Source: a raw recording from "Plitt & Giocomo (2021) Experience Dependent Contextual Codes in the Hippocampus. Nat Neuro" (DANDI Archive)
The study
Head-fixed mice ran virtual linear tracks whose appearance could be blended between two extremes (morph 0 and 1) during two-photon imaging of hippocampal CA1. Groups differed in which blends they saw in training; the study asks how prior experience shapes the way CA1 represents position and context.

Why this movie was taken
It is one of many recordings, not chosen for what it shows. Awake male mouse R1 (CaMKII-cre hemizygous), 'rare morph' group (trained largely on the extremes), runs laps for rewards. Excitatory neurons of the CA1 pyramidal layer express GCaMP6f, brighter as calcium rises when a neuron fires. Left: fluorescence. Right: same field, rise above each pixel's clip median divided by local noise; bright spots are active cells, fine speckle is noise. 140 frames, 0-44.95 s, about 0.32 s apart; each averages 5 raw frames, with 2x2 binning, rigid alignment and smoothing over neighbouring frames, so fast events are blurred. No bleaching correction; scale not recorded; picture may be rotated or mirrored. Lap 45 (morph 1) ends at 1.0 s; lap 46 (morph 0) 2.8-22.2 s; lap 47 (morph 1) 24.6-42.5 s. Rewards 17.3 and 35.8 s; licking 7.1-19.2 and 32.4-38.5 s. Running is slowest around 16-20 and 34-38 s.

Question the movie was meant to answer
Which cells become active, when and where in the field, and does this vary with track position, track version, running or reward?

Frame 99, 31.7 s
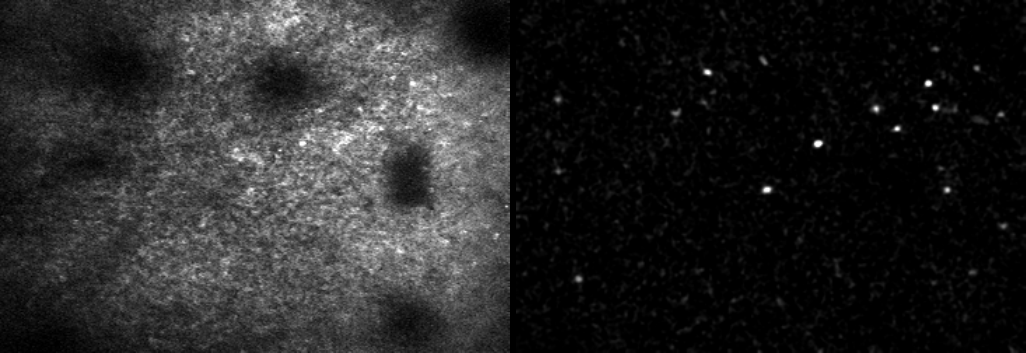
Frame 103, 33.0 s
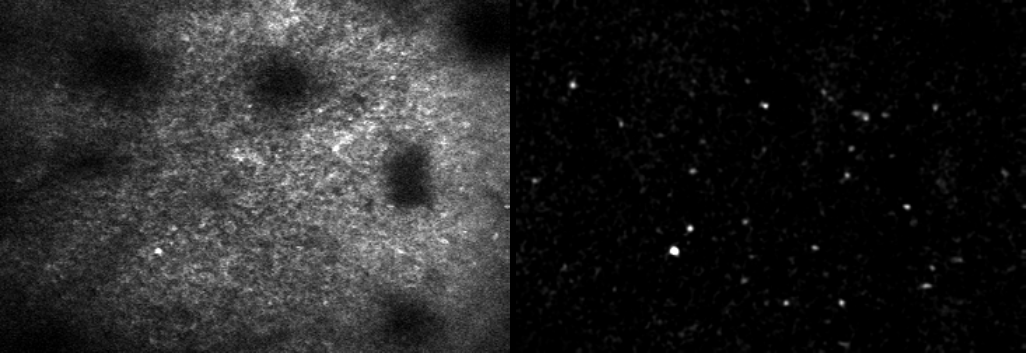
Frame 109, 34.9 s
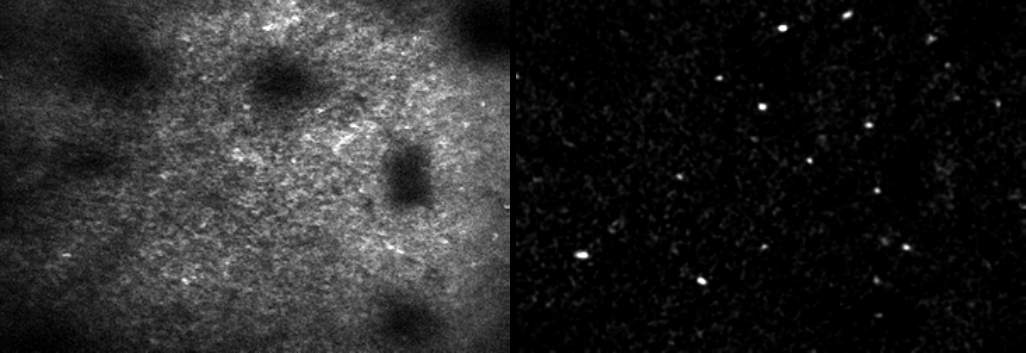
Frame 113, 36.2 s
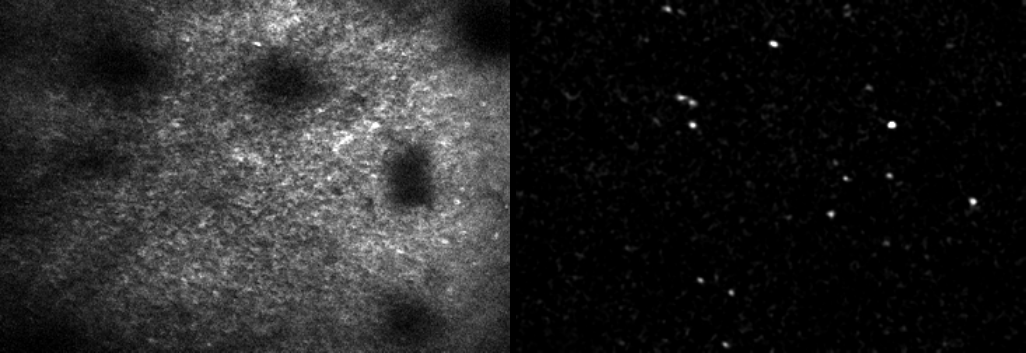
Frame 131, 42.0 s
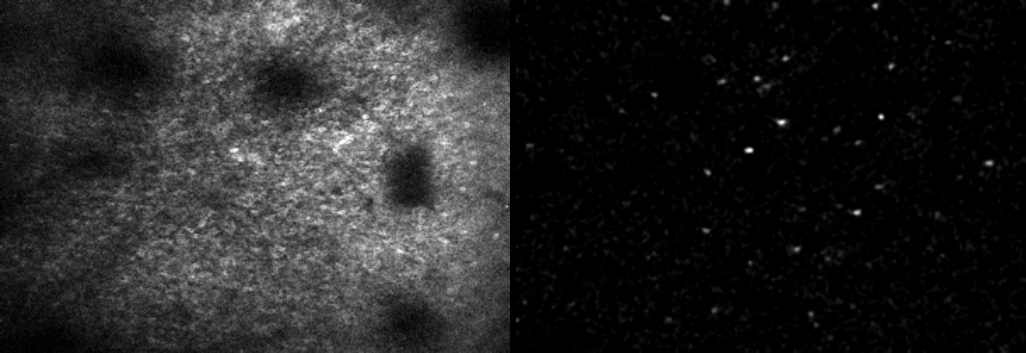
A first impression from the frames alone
The post-reward set dims together, other cells appear, then the same set returns. In the sheets, at least four cells clear or detectable at 36.2 s are again active at 38.5 s: the strong cell beside the rectangular vessel shadow, two weaker neighbours and one toward the tissue edge. A cell far across the field seems to do the same. At 37.2 s the strong cell is much dimmer and most of the others are weak or missing, while a different group near the field margin is clear. The notes report this dip for only one cell. CA1 could be alternating between two assemblies while position hardly changes, as hippocampal networks can do by flickering or by repeated ripple-linked reactivation. A brief axial brain shift is a serious rival, because speckle and diffuse patches also increase at 37.2 s.

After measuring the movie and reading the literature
A few reward-stop cells fade together, then return
At one reward stop, 7 of 19 active hippocampal cells faded within about a second and fired again near the time the mouse set off; this is not brain movement, but it was clear at only one of seven stops in other movies and its cause is untested.

Tests this finding needs but cannot have here are frame-rate wheel speed, unaveraged frames, a field recording and repeat laps. One that could be run, whether fewer cells are active at lower speed, was null in 6 of 6 movies. The cause is therefore inferred.

What is seen: while the mouse stood near 318 cm after a reward, part of its active CA1 population faded and came back. Of 19 cells active at about 36-37 s, 7 are active again among 14 at 38.2-39.1 s; six of these fall to a third or less of their weaker peak at 37.2-37.5 s. The pattern at 36.2 s matches 38.2 s (r 0.66) better than 37.5 s (0.29), the strongest recurrence in the clip. Only 0.6% of time shuffles give six such cells at once. Against it: the moment was chosen after viewing, 12 of 19 cells never return, the two brightest only halve, and shifting the windows by two frames weakens the overlap to the top 8%.

Axial movement is a poor explanation. Static texture was as similar between bright and dim frames as at any such interval, and 213 static puncta kept their brightness (median 1.01). The image did brighten by about 2%, and without a z-stack the test is calibrated only for lateral shifts. Averaging and neighbour smoothing would shallow a dip, not create one, though they could make separate events look synchronous.

The "different group" at 37.2 s is 7-8 cells, within ordinary turnover, and appears once. Nothing shows two assemblies alternating.

F3 shows a clearer case: 16 active cells as it slows, none at 13.6-13.9 s, 13 at 14.9 s, six returning, no cells active only in the dip, static texture kept. It is the only clear case in 7 rewarded stops of five other movies. At several stops in R2 and R3 activity also falls to 1-2 cells, but mostly different cells follow.

The simplest account, at about 45%, is that some place or reward-zone cells quieten when the mouse stands and fire again on leaving: speed bins are 9, 1 and 32 cm/s around the event. Chance overlap of ordinary transients (25%) and recall during immobility (20%) remain open; position and speed disagree at 38-40 s, so the return might precede running.

The source paper could not be found in PMC. The nearest paper opened, PMC13400744, reports that CA1 place cells fire less in immobility and rise at state transitions; reward-zone populations are described in PMC12229899. What remains is a small case of known behaviour in two clips.

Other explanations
1. Chance overlap of ordinary separate transients in cells active near the same place (about 25%). For: chosen post hoc, peaks spread over about 1 s, 12 of 19 do not return, rank weakens to 7.9% with shifted windows, most stops negative. Against: 0.6% of shuffles, top recurrence in the clip, F3.
2. Immobility events (arousal, whisking, ripple-linked reactivation) recalling local place cells (about 20%). For: the return may begin before running; in-field firing at state transitions is published (PMC13400744). Against: F3 is nearly silent in its slow bin. Untested: no LFP, face video or unaveraged frames.
3. Axial brain shift (about 5%). Against: masked static texture 113 vs 117 r=0.876, at the clip's 95th percentile for that lag; a simulated lateral 2 px shift gives 0.63; 213 static puncta at median 1.01; registration residual <=0.05 px. F3 texture is near its median for that lag (0.938-0.939 vs 0.940), puncta 0.98. For: mean image up by about 2%, contrast up by 2-3%, diffuse patches. No z-stack, so axial sensitivity itself is not calibrated.
4. Flicker between two assemblies (about 5%). Against: the second group occurs once, in ordinary numbers, and is missing in F3. Not excluded.

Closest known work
PMC13400744 (opened, passages read): nearest. CA1 electrophysiology in head-fixed mice; place-cell firing in the field falls to 0.38 (active) and 0.24 (quiet) of running rate in immobility, and a subset rises at state transitions. Same: local cells quieten and re-engage in a stop. Differs: imposed brake, spikes and LFP, many sessions. Left as new: only that a few imaged cells do this around a voluntary reward stop, in two clips.
PMC12229899 (opened, passages read): CA1 two-photon imaging in VR; reward-relative cells, densest just after reward-zone start. Passages read describe no dip and return of one set.
PMC5697915 (not opened, abstract): awake replay on arrival and before departure uses current-trajectory cells; bears on rival 2.
PMC12303588 (not opened, abstract opening): ripples in head-fixed rats suppressed after reward; weighs against a ripple reading just after reward.
PMC9715626 (not opened, abstract): spontaneous switching of CA3 representations in rats; nearest listed to the flicker idea.

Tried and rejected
Axial shift as main cause: rejected on static texture and puncta, calibrated only with lateral shifts.
Right-panel normalisation: rejected; the dip is in background-subtracted left-panel traces.
Averaging and smoothing: 5-frame averaging with 1-2-1 smoothing blurs timing and fills in dips, so it cannot make one; it can merge separate events into apparent synchrony. Rigid alignment leaves <=0.05 px. Excerpting to 45 s removes repeat laps and so prevents a place-field test.
Distinct alternating assembly: unsupported.
Speed dependence of active count: null in 6 of 6 movies.
Generality over stops: 1 of 7 rewarded stops elsewhere.
Not possible: unaveraged frames, exact wheel speed, LFP, z-stack.

